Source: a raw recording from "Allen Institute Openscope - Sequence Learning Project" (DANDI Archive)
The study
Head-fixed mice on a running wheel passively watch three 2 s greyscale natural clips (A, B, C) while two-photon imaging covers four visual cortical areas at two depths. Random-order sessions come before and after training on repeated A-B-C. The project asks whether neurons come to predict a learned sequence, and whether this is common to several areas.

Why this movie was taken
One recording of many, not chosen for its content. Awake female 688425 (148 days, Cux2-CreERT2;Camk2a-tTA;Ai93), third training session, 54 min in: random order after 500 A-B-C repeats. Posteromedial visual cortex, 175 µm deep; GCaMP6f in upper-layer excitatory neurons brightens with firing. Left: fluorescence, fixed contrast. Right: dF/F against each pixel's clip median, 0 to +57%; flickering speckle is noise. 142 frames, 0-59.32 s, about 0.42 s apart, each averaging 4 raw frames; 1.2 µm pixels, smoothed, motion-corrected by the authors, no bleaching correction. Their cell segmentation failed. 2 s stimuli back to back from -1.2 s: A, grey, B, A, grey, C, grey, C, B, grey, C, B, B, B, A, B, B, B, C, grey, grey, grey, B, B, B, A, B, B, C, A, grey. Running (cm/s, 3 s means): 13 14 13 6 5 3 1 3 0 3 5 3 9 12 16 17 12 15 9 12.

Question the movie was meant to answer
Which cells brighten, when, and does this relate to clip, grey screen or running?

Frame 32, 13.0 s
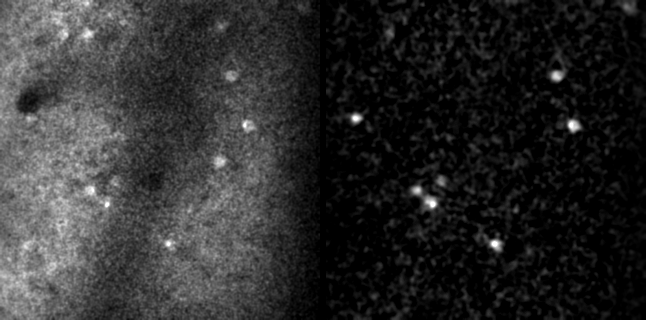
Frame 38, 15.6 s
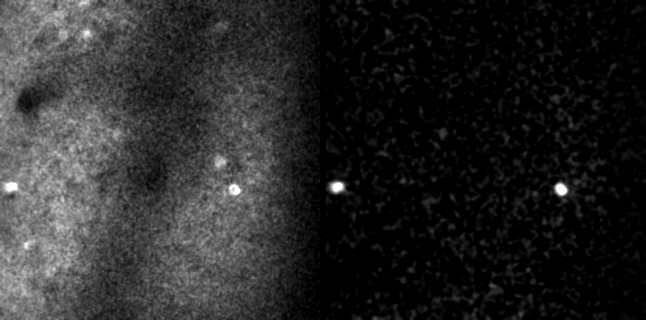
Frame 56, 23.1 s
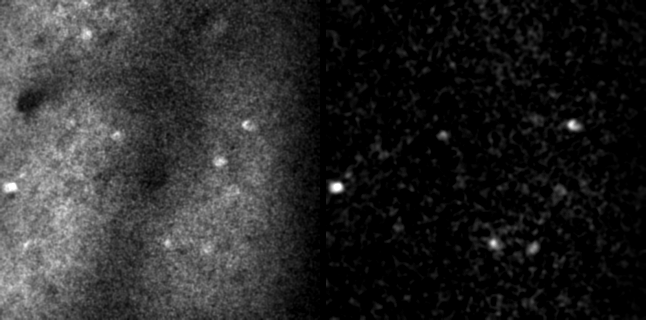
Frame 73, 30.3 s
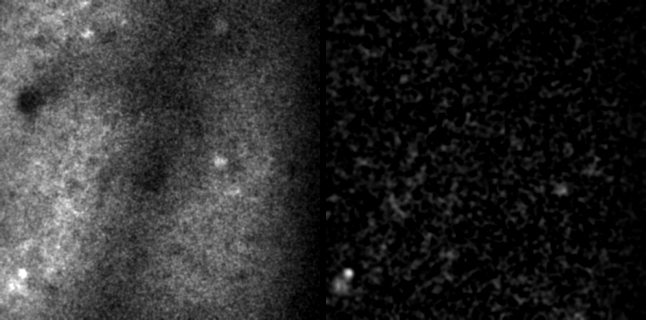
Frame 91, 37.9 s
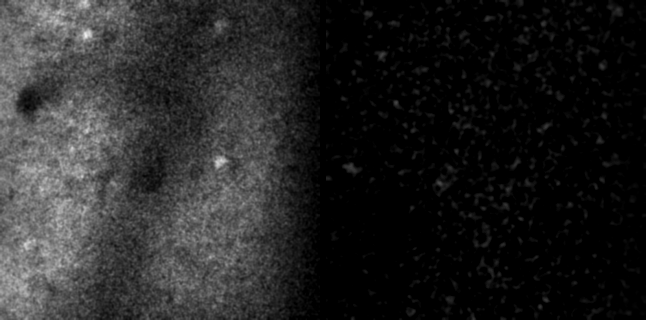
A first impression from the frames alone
One clip is carried by two different sets of neurons, and the changeover is staggered cell by cell. Seen: the pair dominates the Bs from 14.8 to 26.8 s. The usual edge and tapered cells carry the first B and most Bs after 30.8 s. The members do not leave together: in the B after A (29.9 s) the partner fires and the edge cell is silent, and by 32.0 s the other set is back. The late-A cells fire at 28.2-28.6 s, just after the block, in the same places as before and after it, which argues against loss of the imaged plane. From the notes: one pair cell answered all 11 Bs in two other sessions, so its silence here is the anomaly. Inference: gaze position, arousal or cell-specific adaptation changed the input to some cells. A staggered exit fits cell-specific change or receptive fields at different places better than one global state flip. Slow running overlaps the block, but the other set also fires in Bs at 3-5 cm/s.

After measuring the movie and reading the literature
Many visual cells swap responses for twenty seconds
In one minute from one mouse, 14 of 16 cells that answered one film clip strongly favoured either a twenty-second bout or the time outside it, and many cells answering another clip and the blank screen changed too; eye movement or alertness is the likely cause but neither was measured here.

The cause cannot be tested here: pupil and gaze are not in the files. What follows is one minute from one plane in one mouse.

The alternation the first reader saw is real. Two cells, one at the field edge and one beside the steady central cell, brighten by about 50-80% in the Bs at 14.8, 20.8 and 22.8 s; at 24.8 s the edge cell does so and its partner is weaker. They are nearly silent in the first B and most Bs after 30 s. Of 16 B-responsive cells, 3 strongly favour this block, 11 the rest and 2 are shared; for 6 of 16 every trial separates. For B this is mainly loss of the usual cells plus a few strong gains.

It is not confined to B. Over about the same window, 12 of 17 C cells and 8 of 10 grey cells strongly favour one side. C has only five trials and is not significant alone; C plus grey gives p 0.003, B p 0.0013. Searching all blocks returned onsets 6.8-24.8 s, p 0.0003. No A begins inside the block, so A is untested.

Processing is an unlikely source. Counts are similar without background correction, lateral shift is at most 0.1 pixel, and static tissue differs no more than between two later periods (0.973 against 0.975). A small axial shift stays possible. The short excerpt cannot show how common such bouts are.

Running contributes but does not suffice: Bs at the same slow speed just afterwards use the usual cells. Repetition is limited. One of four testable other movies, from the same mouse, has such a block (p 0.0003), in C and grey. The C cells changing there agree with this movie (r 0.70, 17 of 21 same sign), but that rests largely on four cells and a searched block, and is 0.33 with all slow trials. The B swap repeats in neither other session of this mouse; the partner answers 11 of 11 Bs.

Staggered exit is undecided. Cells have their own moments in the clip, so one switch near 30 s explains most of the 28.8 s trial. The edge cell's silence there, the partner's earlier fading and an ordinary A at 26.8 s go against one clean switch.

My best explanation is a bout of different gaze, arousal or both (inference). The nearest paper opened, PMC9481246, already ties changing movie responses to pupil size. What remains new is a reversible twenty-second case, counted cell by cell.

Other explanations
Axial plane shift (8%). For: slowing moves the brain, and a shift under about 10% of the between-day image change is not excluded. Against: template 0.973 v 0.975 drift control; steady cell and vessels unchanged; both sets lie in the same tissue.

Running speed alone (6%). For: mean 4.2 in the block v 10.8 cm/s outside. Against: Bs at 3.5-4.8 cm/s just after resemble block Bs 0.07 and fast Bs 0.40; block mismatch tracks similarity better than speed difference (r -0.75 v -0.42; betas -0.22 v -0.07).

Cell-specific adaptation or independent drift (8%). For: edge cell leaves before the partner, whose response fades at 24.8 s; A looks ordinary at 26.8 s. Against: B, C and grey change over about the same window and the usual cells return.

Chance grouping (3%). For: few trials, one minute, circular-shift test indecisive for C. Against: p 0.0003 for the searched block.

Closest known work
PMC9481246 (opened, passages read) is nearest: population similarity between repeats of a natural movie in mouse visual cortex falls as pupil size differs, with stimulus and behaviour mixed independently in units; eye position is also plotted. Same: unstable movie responses tied to behaviour. Differs: V1 and other areas by Neuropixels, 30 s movie, graded change. Left as new: a reversible change lasting about 20 s, counted cell by cell across two short clips and grey in one PM plane.

PMC11839951 (opened, passages read): discrete LFP states during natural movies linked to pupil and movement. Differs: dwell about 1.5 s; passages concern variability and encoding, not which cells answer.

PMC8397750 (opened, passages read): V1 movie responses as episodes stable in time but variable in gain over weeks; limited impact of eye movement and pupil on its measure. Differs: V1, weeks.

PMC10506534 (opened, passages read): saccade sizes and saccade responses in head-fixed mice; no test of clip-response swaps.

PMC8397766 (not opened, abstract only): natural-movie drift across sessions over weeks.

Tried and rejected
Clip B only: rejected, C and grey change too.
Total swap: rejected, 2 of 16 B, 5 of 17 C and 2 of 10 grey cells are shared.
Running as sole cause: not supported.
Lateral motion: rejected, at most 0.1 px. Axial shift: tested, small shifts remain possible.
Annulus correction as the source: rejected, counts similar without it.
The pair dominating the result: rejected.
Sets exclusive by wiring: not supported, they fire together on other days.
A firmly reproduced second state across days: weakened; r 0.70 rests largely on four cells and a searched block.
Edge cell 4 on other days: out of field in 15326, identity weak in 15294.
Could not be run: pupil and gaze analysis, z-stack comparison, whole-session traces.

